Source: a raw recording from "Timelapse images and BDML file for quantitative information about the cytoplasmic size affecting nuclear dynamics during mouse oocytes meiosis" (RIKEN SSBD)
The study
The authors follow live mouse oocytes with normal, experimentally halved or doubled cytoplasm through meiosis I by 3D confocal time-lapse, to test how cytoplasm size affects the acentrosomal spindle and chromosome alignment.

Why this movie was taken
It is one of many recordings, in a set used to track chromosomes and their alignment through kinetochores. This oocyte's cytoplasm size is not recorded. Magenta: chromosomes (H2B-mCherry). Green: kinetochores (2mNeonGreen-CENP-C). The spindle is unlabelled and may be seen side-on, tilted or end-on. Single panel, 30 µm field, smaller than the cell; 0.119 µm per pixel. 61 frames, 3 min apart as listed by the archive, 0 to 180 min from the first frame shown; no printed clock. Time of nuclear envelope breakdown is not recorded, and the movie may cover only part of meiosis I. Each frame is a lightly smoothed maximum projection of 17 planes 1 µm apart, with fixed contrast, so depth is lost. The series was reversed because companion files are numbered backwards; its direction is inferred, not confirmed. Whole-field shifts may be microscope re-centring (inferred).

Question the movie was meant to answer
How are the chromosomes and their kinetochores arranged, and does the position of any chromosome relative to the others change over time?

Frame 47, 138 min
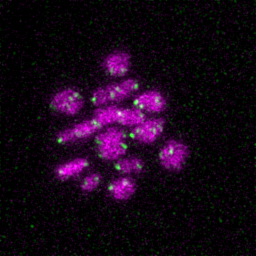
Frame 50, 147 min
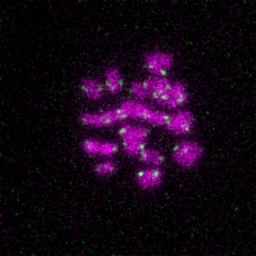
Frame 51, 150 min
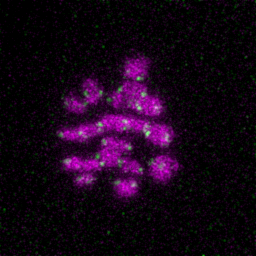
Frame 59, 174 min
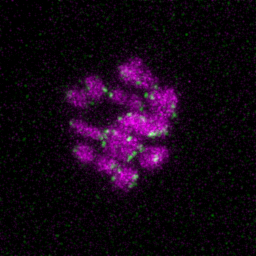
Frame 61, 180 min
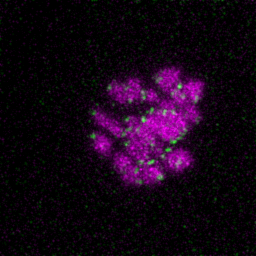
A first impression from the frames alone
Apparent early parting of one bivalent, with a neighbour swap as a serious alternative. Between 162 and 168 min the long H2B body in the lower left is replaced by two separate bodies about 3 µm apart, with no general anaphase. The notes read these as its two homologues, which would be premature separation or a hyperstretched bivalent with an invisible link. On rechecking positions relative to the late arrival, the inner of the two bodies at 168 min lies almost where the small neighbouring bivalent lay at 162 min. The long bivalent could simply have foreshortened into the outer body during the simultaneous spindle turn. The lower edge body at 168 min has two lobes, which leaves room for the small bivalent there instead and keeps the homologue reading alive. Confidence in separation should therefore be lower than the summary states.

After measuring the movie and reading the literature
One chromosome pair shows a gap, not separation
In one dividing mouse egg a single chromosome pair looks split into its two halves for the last six frames, but the halves stay lined up, what is probably the same pair looked split 105 minutes earlier and then whole, and the turning of the spindle may explain when the gap shows, so early separation is not demonstrated.

One bivalent of 20, in one oocyte, looks split in 6 of the last 6 frames. The two tests that would show separation, 3D tracking and a later record, cannot be run here, and a tilt test weakens the timing: the other bivalents' projected length rises from 2.3 to 4.0-4.9 µm (75th percentile, f55 to f57-60) as the gap appears. The maximum projection could therefore have created the apparent moment of parting, though not the two-lobed body itself.

What is seen. The small neighbour stays a third body at 162 and 165 min, then joins the edge bivalent at 168 min. The original note lists that as favouring the swap, but it has the opposite meaning: if the small bivalent is at the edge, it is not the inner body. H2B agrees: 610-686 units for the long body, 322-342 and 325-377 for its successors, 180-253 for the small bivalent. The long body counts once among 20 bodies in end-on frames 24 and 25. The clearest CENP-C spots lie at the far ends, although weak extra spots occur on the outer body and two inner-body spots are ambiguous. The halves are therefore best read as homologues.

They need not be apart. They turn with the spindle and keep its axis within the spread of an intact neighbour (14-40 against 23-34 degrees), with kinetochores 4.8-5.6 µm apart. What is probably the same body showed a similar gap at 57-60 min (saddle 0.37-0.38), then looked continuous (0.73-0.91 at 63-66 min; 0.65-0.92 in sampled frames at 105-162 min) before falling to 0.42-0.24. But it closed as the spindle turned end-on, and its identity through the crowded frames 18-20 is by eye.

Controls: none of 15 hand-picked long bivalents in two other movies had a gap this deep (0.61-0.93). Within this movie 1 of 26 automatic measurements at 165-177 min did (0.38), and automatic pairs in earlier frames reached 0.22, perhaps by mispairing. So I do not claim this chromosome is unique.

The favoured account is one bivalent held by a thin unresolved link (inferred). Signal in the gap exceeds expected blur at 165 min but not at 180 min, so true separation by the end, about 20%, stays open. Bivalents with a gap or no visible mid chromatin are known in mouse and human oocytes (PMC4507009, PMC4755749). The only possible novelty is a gap that really closes and reopens, which a projection cannot establish. The probable source paper could not be read.

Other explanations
1. Lasting separation into univalents by 180 min, about 20%. For: deepest gap at the end (0.24), lobe spacing up to 3.8 µm, no excess signal in the gap at f61. Against: halves stay coaxial, no independent oscillation in 15 min, spacing of 4.8-5.6 µm projected against a 12 µm hyperstretch threshold in 3D (PMC4507009), and a similar earlier gap followed by a continuous body. The movie ends too soon to exclude it.
2. L was always two overlapping ordinary bivalents, about 10%. For: each half has the H2B of an ordinary bivalent (A or B, 235-384), and there are weak extra CENP-C spots on the outer body. Against: 20 bodies with L as one at f24-25, and clear spots at outer ends.
3. Neighbour swap, under 5%. Against: the small bivalent is traced to the edge body in f55-57; inner-body H2B is 325-377 against 180-253.
4. General anaphase, about 2%. Against: no other bivalent is seen opening by f61.

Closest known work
PMC4507009 (Sakakibara 2015; opened), the nearest. Same: live mouse oocytes, H2B-mCherry with CENP-C, 3-min frames; a bivalent with no detectable mid H2B signal while its kinetochores stay on the spindle axis for up to 233 min; also cites weakly associated bivalents. Differs: hyperstretching there is over 12 µm, mostly followed by independent oscillation; here about 5 µm projected. A word search of it for transient, reversal or recovery found no match. Left as new: only a possible earlier gap that later looked closed, not shown to be real closing.
PMC4755749 (Zielinska 2015; opened). Same: gaps between homologues in 'weakly associated bivalents'. Differs: human oocytes, fixed images in the figure described.
PMC2615114 (Drosophila; abstract only). Same: homologues part and rejoin, linked by threads. Differs: achiasmate chromosomes in fly.

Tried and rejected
Body counts by software varied from 18 to 21; only f24-25, checked by eye, were used. Mirrored-tail link test: inconclusive, and against a link at f61. Separate-neighbour control A-B gave saddles of 0.13-0.58, overlapping L, so gap depth alone cannot tell linked from unlinked. Same-movie controls: four hand-picked pairs at f41 had 0.63-0.95 and one intact neighbour 0.58-0.98. Automatic pairs over 3.5 µm at f56-60 (26 pair measurements, same bivalents repeated) had 0.38-0.90, one of them within L's range. In earlier frames automatic pairs reached 0.22-0.29, which may be mispairing across neighbours but cannot be excluded as real gaps. Automated H2B at f52, f58 (small bivalent), f60 and f61 mis-split touching bodies and was not used. At f17 (48 min), saddle 0.73 in a crowded spot, so not decisive.

